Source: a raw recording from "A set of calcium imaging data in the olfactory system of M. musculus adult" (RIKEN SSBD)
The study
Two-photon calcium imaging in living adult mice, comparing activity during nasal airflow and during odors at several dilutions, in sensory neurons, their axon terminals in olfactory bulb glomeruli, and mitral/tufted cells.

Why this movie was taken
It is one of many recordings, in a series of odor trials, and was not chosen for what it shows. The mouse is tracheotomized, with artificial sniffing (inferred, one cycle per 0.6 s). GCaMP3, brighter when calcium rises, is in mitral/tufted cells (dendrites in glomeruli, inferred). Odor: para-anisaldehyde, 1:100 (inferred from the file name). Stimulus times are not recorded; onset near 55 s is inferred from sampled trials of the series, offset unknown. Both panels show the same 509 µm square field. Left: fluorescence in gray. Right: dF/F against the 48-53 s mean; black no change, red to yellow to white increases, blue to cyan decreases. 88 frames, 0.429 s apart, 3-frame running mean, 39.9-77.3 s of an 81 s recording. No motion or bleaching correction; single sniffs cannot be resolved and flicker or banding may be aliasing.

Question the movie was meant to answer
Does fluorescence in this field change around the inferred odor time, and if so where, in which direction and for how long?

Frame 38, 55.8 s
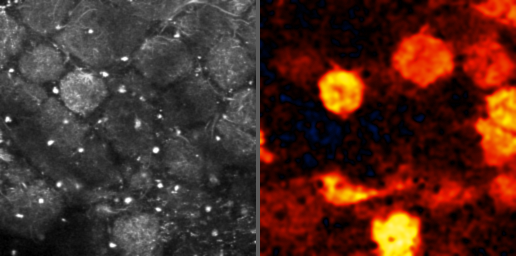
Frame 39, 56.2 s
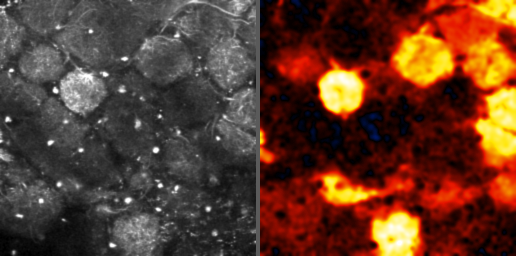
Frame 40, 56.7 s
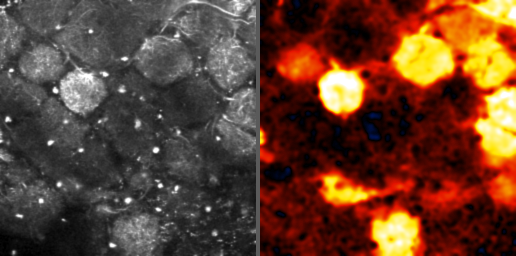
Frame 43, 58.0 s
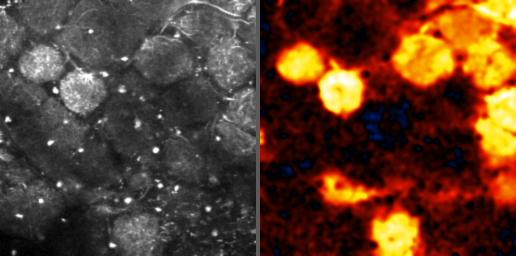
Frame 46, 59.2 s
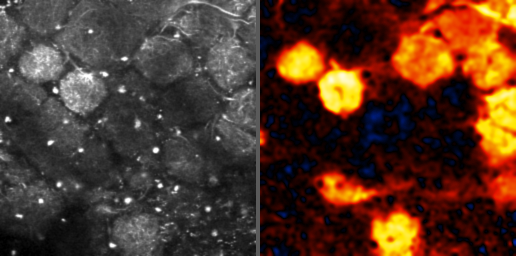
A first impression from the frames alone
One glomerulus lags at both onset and offset and far outlasts its neighbour. Seen: it is only faint when the neighbouring strongest responder is already high. It reaches about 72% by 57.5 s, holds through the general collapse at 67.4-68.7 s, and nears baseline only around 75.6 s. The touching neighbour reaches baseline by 68.7 s. The notes report that the timing repeats in two other recordings. Established: GCaMP3 decay alone is too fast for a tail of several seconds. Inference: the delay belongs to this glomerulus. Slow odor sorption or desorption at its receptor zone, a slowly unbinding or very high-affinity receptor, facilitating glutamate release, or a self-sustaining tufted-cell network could cause it. A high-affinity receptor would explain the long tail but not the late start.

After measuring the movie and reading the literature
One glomerulus starts late and outlasts its neighbours
In one mouse smelling para-anisaldehyde, one relay unit of the olfactory bulb switched on 0.7-0.9 second later than its touching neighbour and stayed partly active for about four seconds after it, in all three recordings; why is not known.

Cause and site are untested: no recording here shows the sensory terminals, another odor, another dilution or the odor itself. What follows is one glomerulus, one odor, one animal, three recordings.

Each glomerulus collects input from sensory neurons of one receptor type. One at the upper left follows para-anisaldehyde with its own clock. With the running mean undone, the touching, strongest responder is already well up at 55.8 s, when this one is still at baseline; it rises at 56.2 s and climbs slowly. Its half-rise lags by 0.70-0.91 s. When most of the field collapses near 68 s it still holds about half its peak, and it reaches 20% of its plateau only at 72.3-72.6 s, about 4 s after the neighbour. This holds in 3 of 3 recordings, whose noise is independent, for 1 of 10 responding regions.

The observation is confirmed. Averaging, drift, bleed-through, saturation and display scaling do not produce it. The neighbours' fast fall shows that indicator and bulk odor supply are fast enough. Some measurements weaken the singularity: against the second-latest region the onset lag is only 0.26-0.59 s; another region keeps 15-21% of its plateau after offset, partly a bright process; a weak edge unit peaks around offset; the tail is bumpy and varies between trials.

The interpretation is partly supported. That the timing belongs to this glomerulus is well supported. A single slow pool with adaptation (2.7-3.5 s) fits onset and tail better than a fast pool with free delay and late offset (rmse 0.049-0.060 against 0.098-0.102), and the same fit returns a fast constant (0.03-0.07 s) for the neighbour. Against it, a model with independent rise and fall is as good, and BIC prefers it in two of three recordings. So one slow cause is sufficient but not shown, and the equation cannot tell lingering odor, a slow receptor neuron, a second ligand or a slow postsynaptic current apart. I lean to an input origin (0.5), because slow-rising and slow-decaying glutamate drive onto mitral/tufted dendrites is published. Circuit blockade modestly changed slow dynamics, so the bulb is not excluded.

The phenomenon is of a known kind. PMC6397951, the nearest paper opened, shows glomeruli with prolonged and slow-rising activity beside fast ones for aldehydes. What remains is the pairing of late start and long tail in one glomerulus, a small addition; the unreadable source figure may already plot it. Decisive tests: image terminals and tufts of this glomerulus together, shorten the odor pulse, and run dilutions.

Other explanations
1) Slow postsynaptic amplification (mGluR-dependent prolonged responses, tufted-cell network), 0.25. For: mGluRs are cited as mediating prolonged odor responses in vivo (PMC8578712); bumpy, trial-varying tail. Against: would not by itself delay the first response unless input is weak. Not tested.
2) Lateral inhibition from the early neighbour delays onset, with another cause for the tail, 0.1. For: NEIGH is up when LATE is silent; the two-cause fit is as good as the one-pool fit. Against: LATE rises while NEIGH is at its peak and no dip precedes it.
3) Very high-affinity or slowly unbinding receptor with a fast odor clock, 0.1. Fits a tail, not a late start. Fits with tau 0.1 s or less were poor, but the lowest half-saturation tried was 0.02 of the odor level; lower values and slow unbinding were not modelled, and slow unbinding is mathematically a slow pool. High affinity on top of a slow pool is not excluded: affinity was not identifiable.
4) Second compound (contaminant or nasal-enzyme product) that accumulates and clears slowly: a special case of slow input, within its 0.5; not tested.
5) Artefact (smoothing, drift, bleed-through, copied file, display): below 0.02 by checks. Locally slower indicator: about 0.03; LATE F0 is 72 against 58 in NEIGH, and buffering would not delay the first rise.

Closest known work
PMC6397951 (passages read): nearest. Mouse bulb, aliphatic aldehydes: some glomeruli prolonged after the stimulus, others declining fast, others slow-rising and peaking long after offset (Fig. 2A); timing depends on the glomerulus-odor pair. Differs: wide-field synapsin-GCaMP6f, mixed cell types. Left as new: late onset and long tail measured together, trial by trial, in one mitral/tufted glomerulus beside a fast touching one. That is small.
PMC8059884 (passages read): glutamate on mitral/tufted dendrites shows, repeatably, prolonged increases after offset and slow facilitating rises, differing between glomeruli for one odor. Differs: 2-4 s odors, listed as separate patterns.
PMC8578712 (passages read): direct sensory input gives most of the drive; circuits modestly affect slow dynamics.
PMC13066794 (passages read): mitral/tufted glomeruli after offset, odor-specific activity for tens of seconds, inverted relative to the odor response. Differs: here the same glomerulus stays positive; the negative right-hand regions resemble that inversion.
PMC6768483 (passages read): T90 of sensory input varies with odor and bulb region, discussed with airflow and sorption; no matched offset tail in the passages read.
Not opened: Spors et al. 2006 (PMC6674558, not in the collection); Patterson et al. 2013 (seen only as a citation).

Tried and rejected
Smoothing (unsmoothed reconstruction, a check, which assumes a flat baseline at its start), bleed-through (annulus and bands), drift, duplicates and saturation, copied trials and display scaling: rejected. Fast pool with free delay and offset: poorer in 3 of 3. My claim that two separate causes are not needed: withdrawn as a preference, since BIC favours two causes in 2 of 3. Receptor affinity: not identifiable. Weakness as the cause of lateness: not simply, since a weaker region (peak 0.74-0.90) is 0.26-0.59 s earlier, though it is the second-latest. Sniff-locked tail: correlations were inconsistent; the 71-72 s bump matched in two recordings (r 0.70), not the third. Source-paper search failed.

